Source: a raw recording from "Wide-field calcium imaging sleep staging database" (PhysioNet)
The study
The collection holds GCaMP recordings of 12 mice at 16.81 Hz, divided into 10 s epochs that the authors scored as wake, NREM sleep, REM sleep or artefact. As its title says, it is a database for sleep staging from wide-field calcium imaging.

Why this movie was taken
It is one minute of one recording of mouse Ms3, not chosen for what it shows, so it may be uneventful. The authors scored all six 10 s epochs as awake. It is a single view of the whole dorsal cortex, live; the front of the brain appears to be up, and outside the brain is black. GCaMP reports calcium; single cells are not resolved. Mid-grey is baseline, white +3.1% and black -3.1%, with one contrast for the whole movie, so grey levels cannot be compared directly with other movies. The whole-brain mean appears to have been removed: shared slow waves are hidden and regions can look opposed. The 504 frames cover 0 to 60 s (about 0.12 s apart), each the mean of 2, enlarged 4-fold. Scale, exact genotype and any stimulus are not given.

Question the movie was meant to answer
How does calcium activity vary across the dorsal cortex over this minute, where and when does it change, and does its pattern differ between the scored epochs?

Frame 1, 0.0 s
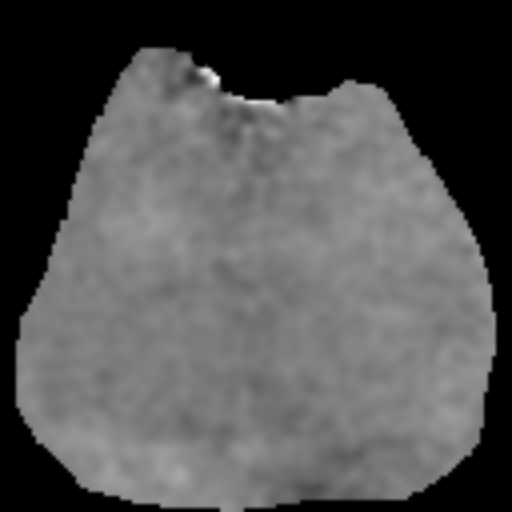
The dorsal cortex of an awake mouse is filmed here as two hemispheres side by side, with frontal and motor areas toward the front, somatosensory areas at mid-level and to the sides, retrosplenial cortex along the posterior midline and visual areas at the back. When cortical neurons fire, calcium enters through voltage-gated channels and GCaMP brightens, so each point sums the activity of many cell bodies, dendrites and axons. In other mice, callosal and thalamic connections often make matching areas of the two hemispheres rise together, and waking activity tends to be regional and linked to movement or arousal, whereas NREM brings large slow waves. The recording asks how such patterns vary over a minute scored entirely as wake.

At this moment no region is strongly active relative to the rest: most of the cortex lies close to baseline. Posterior cortex shows a faint imbalance, slightly raised on one side and lowered near the midline of the other, and one anterior lateral area is marginally raised. Because the shared mean appears to be removed, a uniform rise or fall would not show. The sharp bright rim beside dark patches at the front edge is probably brain movement or a vessel rather than firing.

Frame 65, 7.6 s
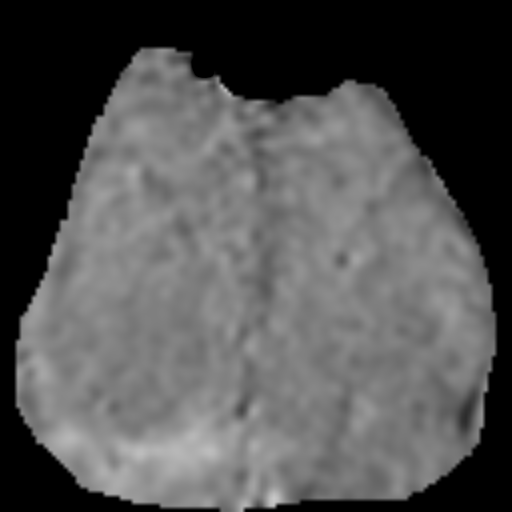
The brain begins to drift sideways, and the posterior edge of one hemisphere brightens alongside it. That strip rises to about +1% at 0.4 to 0.7 s, drops to +0.2% by 1.4 s, then climbs again, gently and steadily, to about +1% at 7.6 s. Over the same seconds, small vessels along the midline and within one hemisphere acquire light-dark pairs with the dark member always on the same side, and their contrast grows steadily from zero to about 1%. The dark line along the midline, where the superior sagittal sinus runs, appears with them. Sustained visual firing in one hemisphere could raise the strip, but a rise that keeps pace with the displacement, and has no match in the opposite hemisphere, fits an edge sliding under the camera at least as well.

A weaker, smoother change is the better candidate for calcium. Between about 1.5 and 2.5 s mid-hemisphere cortex rises by 0.2 to 0.3%, mostly on one side, while frontal cortex dips by about 0.2% on both sides; by 4 s both have gone, and cortex near the middle of the midline is slightly low. These soft-edged changes come before the vessel pairs are strong and could reflect shifting sensory and motor activity, although mean removal may exaggerate their opposition. No wave crosses the cortex.

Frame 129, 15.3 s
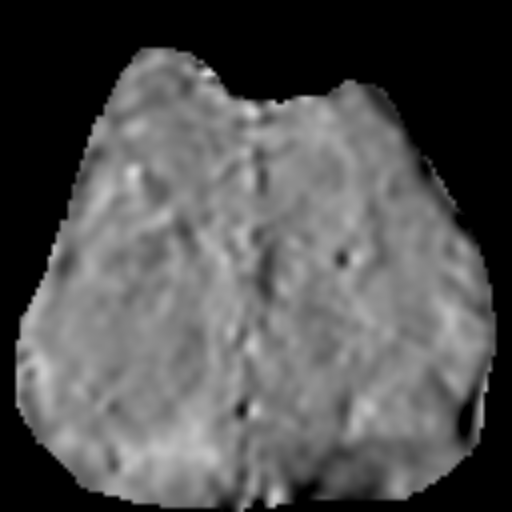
The brain keeps drifting sideways, and the tissue at its back edge then begins to jump. Vessel-pair contrast grows without a break, from about 1% to 2.5%, and the one-sided posterior rise holds near +1% until 13.5 s. The mid-hemisphere cortex in front of it dips by about 0.3%, more than its partner on the other side, and is back at baseline by 15.3 s. Mean removal acts equally on both sides, so it cannot explain that difference; slightly lower local firing or the drift itself could.

The main new change starts at 13.6 s, when the posterior edge of the opposite hemisphere falls by more than 1%. About 0.2 s later the strip is raised on both sides, up to +2.6% in the first hemisphere, and by 14.2 s both sides are dark along the same front edge. It keeps swinging until 15.3 s, when the opposite side is dark again. Opposite signs within a few tenths of a second, along one fixed edge, fit displaced tissue near the transverse sinus much better than visual neurons being excited and then silenced. The mouse probably starts to move here, though no behaviour is recorded.

Crossing the 10 s epoch boundary brings no change, consistent with continued wake.

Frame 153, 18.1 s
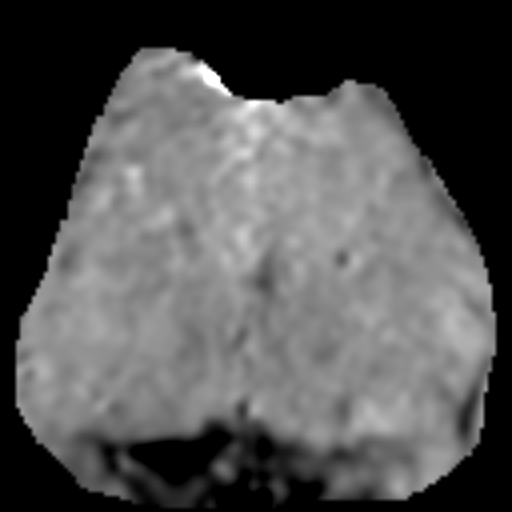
The mouse is probably moving now, and its brain or the tissue behind it shifts repeatedly. The posterior strip of both hemispheres darkens at 16.2 s and recovers within 0.25 s. At 16.6 s the lateral posterior cortex of one hemisphere falls beyond -3.1%; one frame later the adjoining rim is bright, at 16.8 s the strip is raised on both sides, and at 16.9 s it is dark on both sides before recovering by 17.0 s. From 17.9 s it falls beyond -3.1% and stays there to 18.1 s. Vessel-pair contrast drops from about 3% to below 1% and back to 2% during the 16.3 to 16.9 s burst, so the whole brain slid partly back and out again. Calcium leaving neurons, and probably vessels changing width, would be too slow for such reversals. In other head-fixed mice, running onset, chewing and licking are the strongest drivers of brain movement under the skull (PMC12119086).

Medial frontal cortex rises at 17.6 s, before the deep posterior drop, so mean removal alone is unlikely to explain it. It is centred on the midline and broadens, more to one side, by 18.1 s. Movement-related firing in secondary motor cortex is plausible, but the sagittal sinus could contribute.

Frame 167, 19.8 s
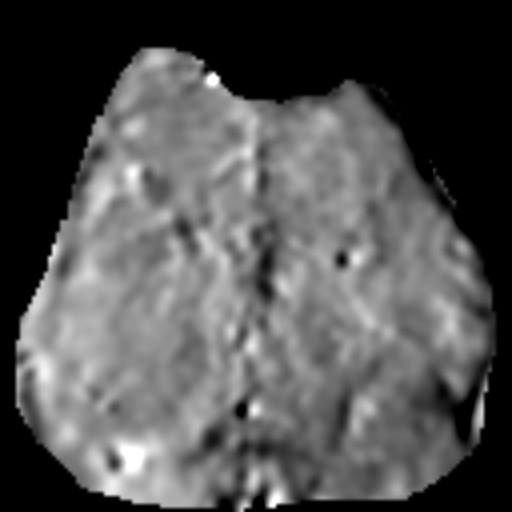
The brain appears to shift sideways under the camera at 19.8 s, probably as the mouse moves more vigorously. Within about a quarter of a second, small vessels across both hemispheres gain sharp light-dark pairs, many with the dark member on the same side, while one lateral margin brightens and the other darkens. A displaced dark vessel would produce this pattern; a calcium wave would not.

Before that, the posterior strip is deepest at 18.7 s, partly recovers by 19.0 s, darkens again by 19.6 s and is largely lifted at 19.8 s, which supports repeated tissue or sinus movement over neuronal silencing. The remaining cortex lightens at 18.7 and 19.6 s, probably because mean removal offsets the dark strip.

Medial frontal cortex stays raised until 19.6 s but is strongest when the strip is darkest, and its broad rise is lost at 19.8 s. This coupling weakens my earlier case for movement-related firing, though motor activity could still contribute.

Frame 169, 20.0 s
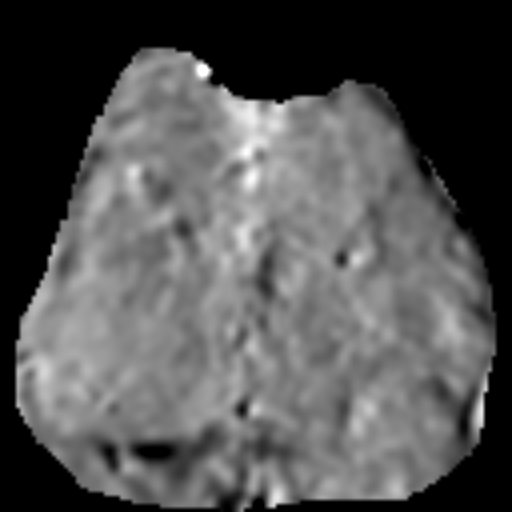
The tissue at the posterior edge of one hemisphere is most likely being displaced as the mouse keeps moving. A patch there widens into a band above the +3.1% limit at 19.9 s, then part of it falls below -3.1% at 20.0 s. Even in a fast GCaMP6f mouse line, calcium signals take about 0.14 s to fall by half after strong firing and do not swing far below baseline (half-decay from PMC4177405), so a reversal this large within about 0.12 s is too fast for calcium leaving neurons. A venous sinus changing volume would probably also be too slow. The vessel pairs keep their orientation but lose about a third of their contrast, suggesting that the sideways shift partly relaxes.

Medial frontal cortex brightens again around the midline at 19.9 s and stays raised at 20.0 s, although the strip has reversed. I tied this rise too closely to strip darkening earlier; its persistence leaves room for movement-related firing in secondary motor cortex. Its brightest spots still lie along the midline, however, where the sagittal sinus could contribute. Much of the remaining cortex stays near baseline.

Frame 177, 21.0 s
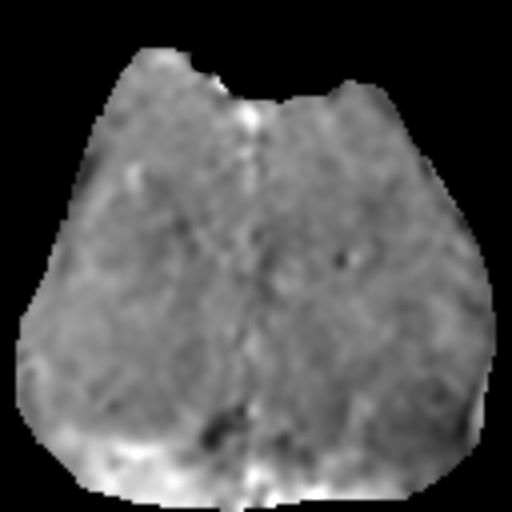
The tissue at the back of the brain keeps being displaced as the awake mouse moves. The posterior strip darkens across both hemispheres by 20.2 s, returns close to baseline by 20.4 s, partly darkens on one side at 20.6 s, then brightens by 20.9 and 21.0 s. A curved dark streak beside the posterior midline appears with that brightening; its shape suggests a vein or sinus edge near where the transverse and sagittal sinuses meet. Vessel pairs weaken but keep their orientation, so the sideways shift relaxes only partly.

Medial frontal cortex loses most of its rise by 20.4 s, regains it at 20.6 to 20.9 s almost as strongly and as broadly as before, then shrinks to a compact spot at the anterior midline at 21.0 s. The second rise comes while the strip is near baseline, so it is not simply the strip's mirror image. Movement-related firing in secondary motor cortex remains possible, but the signal is still centred on the midline, so the sagittal sinus does too.

Lateral posterior cortex opposite the brightest strip stays low from 20.1 s, by 1 to 2%. Reduced local activity is possible, but the adjoining margin is moving, and a similar patch fell with the jump at 16.6 s.

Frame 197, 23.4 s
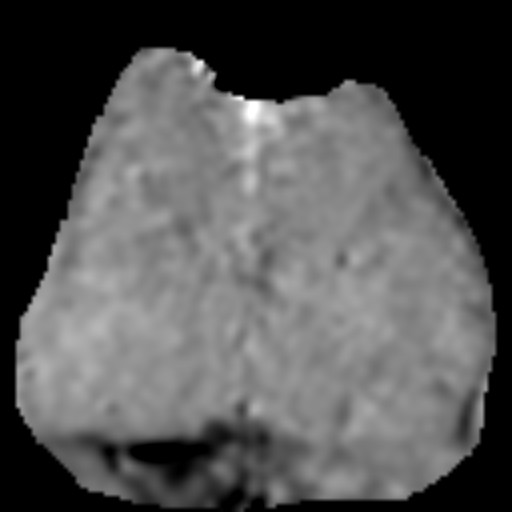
The tissue behind one hemisphere flips, rests briefly and is displaced again, perhaps as the mouse pauses and then moves. The posterior strip is bright across both hemispheres at 21.4 s, and one frame later, within about 0.12 s, it is dark on one side only. It lies near baseline at 22.2 and 22.5 s apart from a rise of about 1% around the posterior midline. It falls beyond -3.1% in places at 23.0 s, recovers by 23.2 s, and falls again by 23.4 s, spreading toward the midline. The dark band returns to the same place with the same straight front edge, which fits a fixed structure such as the transverse sinus better than silenced visual cortex.

Frontal cortex dips on both sides at 21.2 to 21.4 s, and the anterior midline spot turns dark with it; both recover by 21.6 s. Posterior mid-hemisphere cortex dips on one side only, so mean removal, which acts everywhere equally, cannot be the whole cause; reduced firing or front-to-back displacement could contribute. The low lateral posterior patch clears from about -2% to baseline within one frame at 21.8 s, too abruptly for recovering neurons. The midline spot then returns in place, favouring the sagittal sinus over motor firing.

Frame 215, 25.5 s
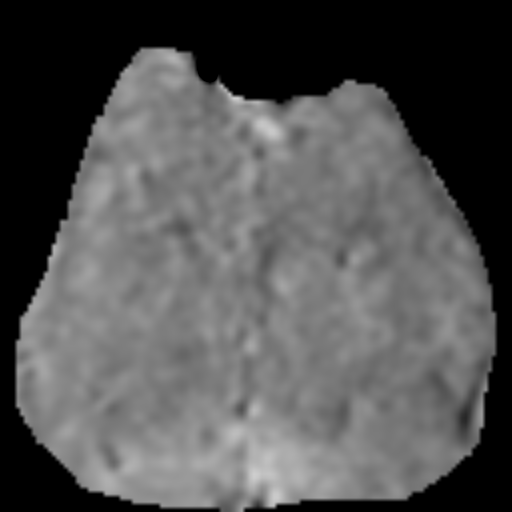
The venous sinus or tissue behind the brain is probably settling back after the last displacement. The one-sided posterior dark band is still beyond -3.1% at 23.7 s, shrinks by 24.1 s and is almost gone at 24.5 s, then briefly returns as a thin line in the same place at 24.8 s. Silenced visual cortex would be unlikely to recover and fail again along one fixed line, so a small repeat movement or sinus filling fits better.

By 25.5 s the posterior cortex is modestly raised on both sides, most strongly beside the midline in the opposite hemisphere, where a rise also appeared at 24.1 s. Its soft borders leave room for retrosplenial or visual firing, but it occupies the same unstable strip. The cortex in front loses its slight rise as the dark band lifts, as mean removal would predict.

Vessel pairs persist, so the sideways shift has not fully reversed. The anterior midline streak fades, leaving a spot just off the midline at 25.5 s; this is less fixed than I described, so a moving vessel or local firing remains possible.

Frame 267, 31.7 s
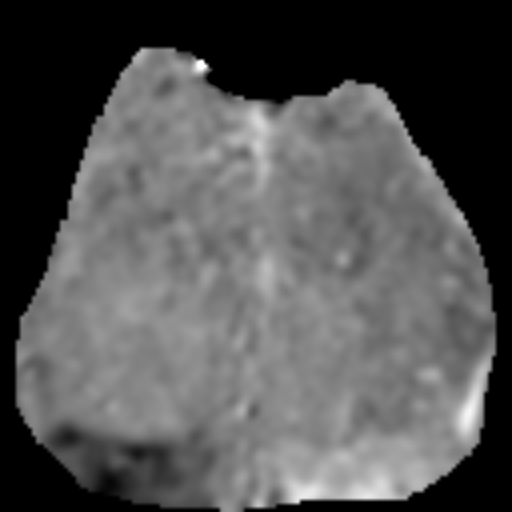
The posterior strip rises slowly, then the brain slides to the other side of its starting position as the mouse moves again. The rise builds to about 1.5% by 27.5 s in one hemisphere and around the midline, reaching forward there, while the lateral strip of the opposite hemisphere gains only about 0.2%. It collapses to near zero in the first hemisphere within about 0.12 s at 27.7 s, partly returns by 28.0 s and then holds near 0.7% until 29.8 s. Retrosplenial and medial visual firing could build this way, but such a collapse is faster than GCaMP usually decays, and the band fills the unstable strip. The vessel pairs strengthen slightly through all this, so slow displacement may contribute.

From 29.9 s the strip darkens on one side along its familiar front edge. At 30.4 s the opposite lateral posterior cortex drops sharply, and one frame later its margin and posterior edge are bright, the same sequence as at 16.6 s. Vessel-pair contrast halves at 30.5 s, passes zero at 31.5 s and is reversed by 31.7 s, so the dark band leads the sideways reversal by over a second and must have a further cause. Midline streaks at 31.7 s probably reflect the sagittal sinus.

The change falls near the 30 s boundary, but both epochs are scored wake.

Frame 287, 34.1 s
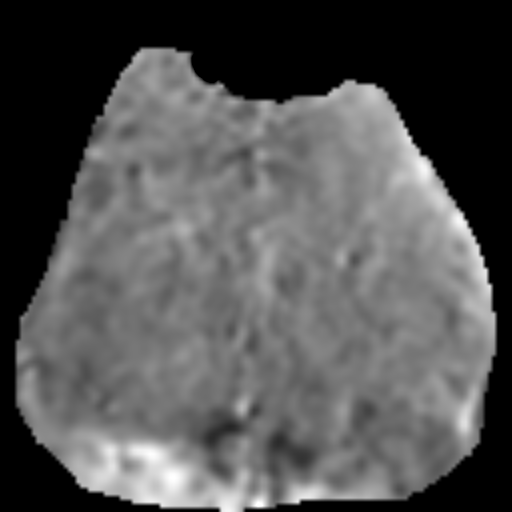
The brain slides further to its new side and starts to settle, then the tissue behind it jumps as the awake mouse moves again. The reversed vessel pairs are strongest at about 32.8 s, at nearly 3% contrast, then ease to under 2% by 34 s. The one-sided posterior dark band is deepest at 32.2 s, fades unevenly and is within 1% of baseline from 33.1 to 33.9 s. The same strip then gains 1.5% in about 0.12 s and is near +3.1% in places by 34.1 s, with curved dark patches beside the posterior midline. A similar dark curve accompanied brightening near 21 s, which favours a recurring displacement where the sinuses probably meet over a burst of visual firing. The vessel pairs hardly change during this jump, so it is not a sideways shift; tilt, depth or local tissue movement fits better.

The anterior midline streak intensifies until about 33 s, then largely fades by 34.1 s. Sagittal sinus movement explains this better than motor firing. Mid-hemisphere cortex in front of the dark band falls from about +0.4% to -0.3% as the band lifts, but the other hemisphere stays flat. Mean removal acts on both alike, so it cannot be the cause; local blood volume, displacement or firing could be.

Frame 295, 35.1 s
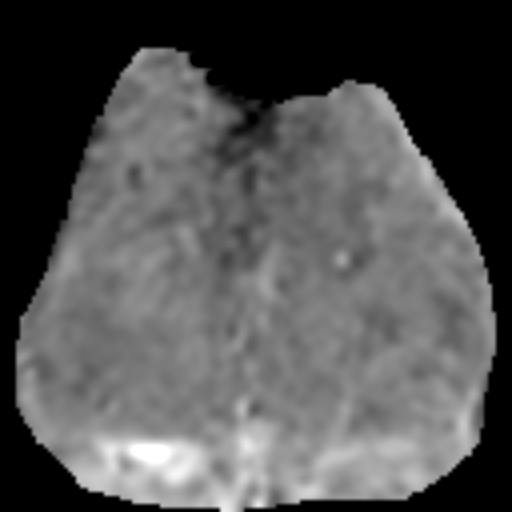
The front of the brain is probably now shifting as well, or the anterior sagittal sinus is filling with blood, as the mouse keeps moving. Medial frontal cortex starts to darken at the anterior midline at 34.2 s and falls beyond -3.1% by 34.5 s, with a shallower dip spreading over both sides. By 35.0 s this has narrowed to a dark midline line, and it widens again at 35.1 s. Neurons in secondary motor cortex could be firing less in the broad part of the dip, but the deep core's rapid partial recovery and return along the midline fit a vessel or moving tissue better.

The posterior strip stays high on one side, while its dark curves largely fade by 35.0 s and the midline and opposite side rise by 35.1 s. Front low with back high reverses the pattern near 18 s, so the brain may be tilting. The strip was already bright before the front darkened, however, so the two are not tightly locked. Mid-hemisphere cortex lightens at 34.5 s, probably through mean removal.

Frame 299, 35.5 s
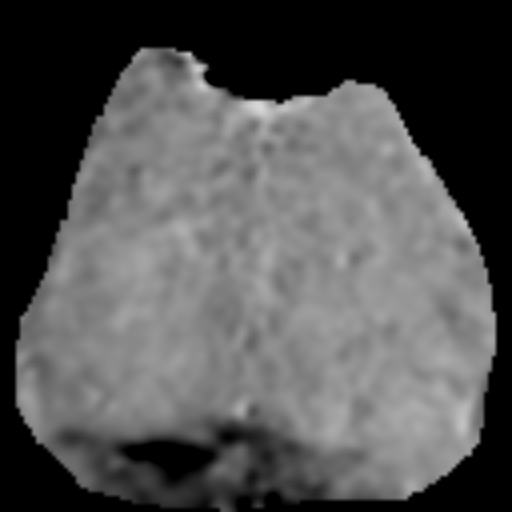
The brain probably rocks back, or blood volume in its venous sinuses reverses, as the awake mouse keeps moving. Posterior tissue in one hemisphere falls from above +3.1% to near baseline by 35.3 s, and only a small dark patch shows at 35.4 s. By 35.5 s the strip is below -3.1% where it had been brightest, and the darkening crosses the midline. Losing calcium signal could explain part of the early fade, but the last plunge, within about 0.12 s and along the same front edge, fits the transverse sinus or moving tissue better than silenced visual cortex.

Medial frontal cortex recovers over the same interval: its dark core narrows at 35.2 s, is nearly gone by 35.4 s, and gives way to a bright front rim at 35.5 s. This opposite swing strengthens the tilt idea, which I had treated as only loosely supported. The posterior midline vessel pair keeps its orientation, so a sideways shift is not the main cause. The slight lightening of the remaining cortex at 35.5 s is probably mean removal.

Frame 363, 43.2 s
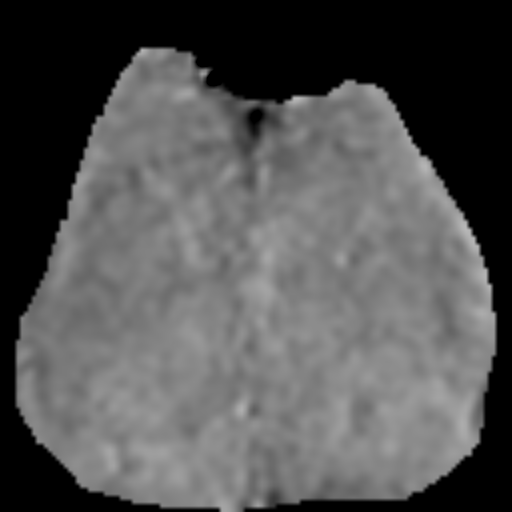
The tissue at the back of the brain keeps being displaced until just after 40 s, then settles. The posterior strip is mostly recovered by 37.1 s, but falls again along the same front edge and returns to nearly full depth at 38.3, 38.6 and 40.1 s. At 39.8 s the opposite lateral posterior cortex darkens, and about 0.1 s later its margin and posterior edge flash bright, as at 16.6 and 30.4 s. The strip then recovers within about half a second and is near baseline by 40.8 s, with a low patch beside the midline lingering to about 41.9 s. Repeated drops to one fixed edge favour displacement near the transverse sinus over silenced visual cortex. The mouse probably stops moving here, though the movie does not show it.

The anterior midline behaves differently: it darkens from about 42 s and falls beyond -3.1% at 43.2 s, as a compact core with a shallow surround, when the back is almost flat. Local filling or movement of the anterior sagittal sinus fits this better than motor cortex silencing. Because front and back no longer swing oppositely, my whole-brain tilt explanation was too strong.

The vessel pairs keep their orientation at about half their 32.8 s strength, so the sideways offset persists. The mid-hemisphere rise fades on both sides with the dark strip, as mean removal predicts. Both epochs around the 40 s boundary are scored wake.

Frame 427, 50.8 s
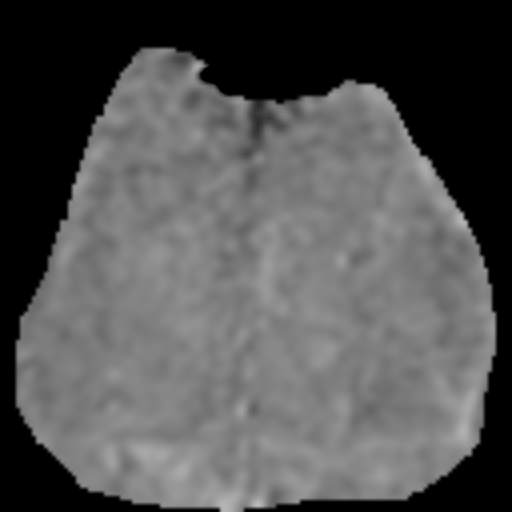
Most of the cortex stays quiet, with one brief displacement at the back and a flickering mark at the front. At about 46.3 s a dark band crosses the posterior cortex of both hemispheres along the familiar front edge, reaches about -1.5% and is nearly gone one frame later, about 0.12 s on. That is too quick for neurons falling silent and firing again, so a small twitch of the tissue is more likely.

The dark core at the anterior midline changes shape between neighbouring frames. It breaks into spots near 44.4 s, is compact and close to -3.1% again at 44.6 s, spreads at 46.5 s, and is nearly gone at 48.3 and 49.5 s. By 50.8 s a thinner, branching dark streak lies there. That shape suits the sagittal sinus with its tributary veins better than silenced motor cortex.

Posterior cortex brightens by up to about 1% on both sides at 48.3 s, along with one lateral margin, and has mostly faded by 49.5 s. A brief visual response is possible, but the band again has a sharp front edge in the unstable strip. It peaks when the anterior dark core is absent, further evidence against simple whole-brain tilt.

The posterior midline vessel pair keeps its orientation, so the small offset persists. The pattern changes little across the 50 s boundary, and both epochs are scored wake.

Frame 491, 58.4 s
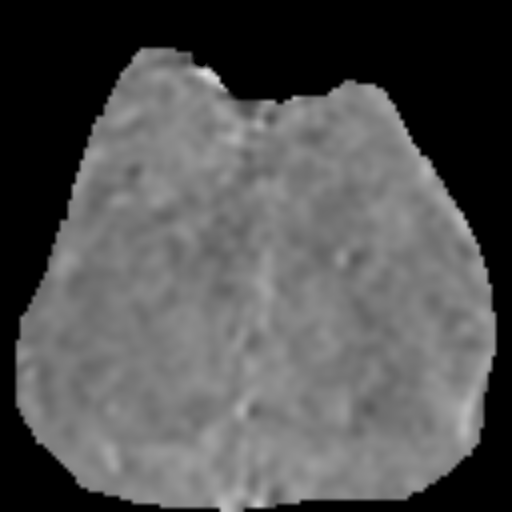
Most of the cortex stays near baseline, but one more brief displacement strikes the back at 57.3 to 57.8 s. The lateral posterior cortex of one hemisphere falls by about 1.5% at 57.5 s while the strip of the other side brightens. One frame later the dark patch has lifted and its margin flashes bright, and within another half second the strip is back to baseline. This is the sequence seen at 16.6, 30.4 and 39.8 s, so tissue movement, probably as the mouse twitches, explains it better than visual neurons switching off and on within 0.12 s. Frontal cortex also rises by about 0.5% for a single frame, too briefly to assign to motor firing.

At the front, the branching dark streak breaks up by 52 s, and dark and bright patches come and go at the anterior midline from frame to frame, with a bright patch at 56 s and a dark spot beside a bright one at 57.1 s. I read a fixed venous tree too confidently at 50.8 s. Shifting tissue or fluid, or movement of the sagittal sinus, fits better.

Posterior cortex is nearly flat again at 58.4 s. The posterior midline vessel pair keeps its orientation, so the small offset persists. This relative calm contrasts with 13.6 to 40 s, although all epochs are wake, so probable movement separates them better than sleep stage.

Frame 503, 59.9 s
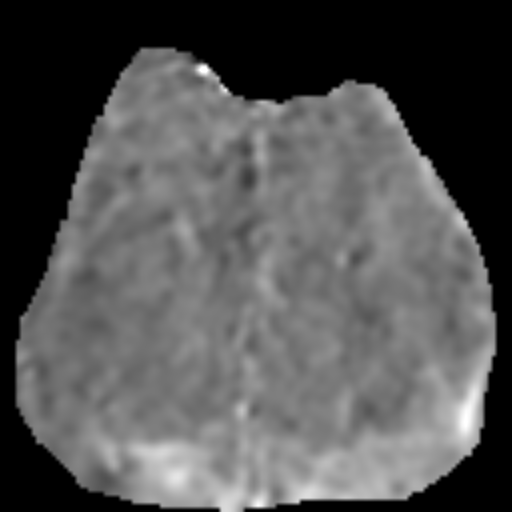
The mouse probably moves again just before the minute ends, displacing the tissue behind its brain. Posterior cortex stays close to baseline until 59.4 s and dips slightly on one side at 59.6 s. At 59.8 s lateral posterior cortex on that side is dark while the opposite strip has already risen, and by 59.9 s the strip is raised by about 1% across both hemispheres and the lateral margin has flashed bright. This order, dark patch first and bright margin next, repeats the event at 57.5 s.

GCaMP can rise this fast, so a visual or retrosplenial burst in both hemispheres is possible. However, the rise has the familiar abrupt front edge and follows the same sequence as earlier displacements. Fresh dark spots beside the anterior midline also favour displacement. The slight darkening of the remaining cortex, on both sides, fits mean removal. The posterior midline vessel pair keeps its orientation, so there is no sideways reversal.

The recording stops before showing whether the strip recovers. Its largest changes come and go within wake-scored epochs, so they do not mark a change of sleep state.

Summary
In awake dorsal cortex, firing lets calcium into neurons and GCaMP brightens, but blood volume and brain movement also alter the light reaching the camera. Here movement probably dominates the large changes. From the first second the brain drifted sideways, shown by light-dark vessel pairs growing together across the cortex to 15 s, while the posterior edge of one hemisphere brightened slowly with them. From 13.6 to 40 s tissue at the back jumped repeatedly, often past ±3.1% and reversing within 0.12 s, while medial frontal cortex rose intermittently (17.6 to 24 s). The sideways shift peaked at 19.8 s, reversed at 31.5 s and stayed reversed to the end. The posterior strip of one hemisphere and the midline rose slowly from 25 to 27.5 s, then collapsed within one frame. Front and back swung oppositely at 34 to 35.5 s. After 40 s only brief jumps remained (46.3, 48.3, 57.5 and 59.8 s), with a flickering anterior midline. Smooth changes of 0.2 to 0.3% in frontal and mid-hemisphere cortex near 2 s are the better candidates for calcium. No travelling calcium wave was evident.

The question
The movie answers this partly. Signal varied most in the posterior strip and at the anterior midline, mainly at 13.6 to 40 s, while mid-hemisphere cortex stayed mostly within ±0.5%. How much is calcium activity is unclear: fixed edges, vessel pairs and reversals within 0.12 s favour movement. Frame-to-frame change in the strip was about three times larger in the second to fourth epochs than in the others, but started and stopped inside epochs, not at their boundaries. Because all six were scored wake, the movie cannot compare sleep stages, and mean removal would hide shared slow waves. In two other recordings of this mouse, abrupt strip jumps were smaller and more frequent in wake than NREM, but the anterior midline fluctuated in both.

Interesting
1. Vessels keep a sideways offset for many seconds. The posterior midline pair and a mid-hemisphere pair rise and reverse together (19.8, 31.5 s), and the reversed offset remains at 59.9 s. The brain may settle into a new position after movement or a posture change. I am confident of displacement, unsure of its cause. Image registration with body video could test it.

2. One displacement sequence recurs: lateral posterior cortex of one hemisphere darkens, and about 0.1 s later its margin and posterior edge flash bright (16.6, 30.4, 39.8, 57.5 and 59.8 s). A stereotyped twitch, such as chewing, licking or starting to run, which move the brain in other mice (PMC12119086), may drive it; moderately sure. Jaw and neck muscle recordings and calcium-independent fluorescence could test it.

3. The posterior strip of one hemisphere and the midline rise for about two seconds (25.5 to 27.5 s), then fall by 1.5% in one frame and partly return. Arousal-related retrosplenial or visual firing is possible, but low confidence: the collapse is faster than GCaMP usually decays. Pupil tracking, local electrodes and GFP-only control mice could test it.

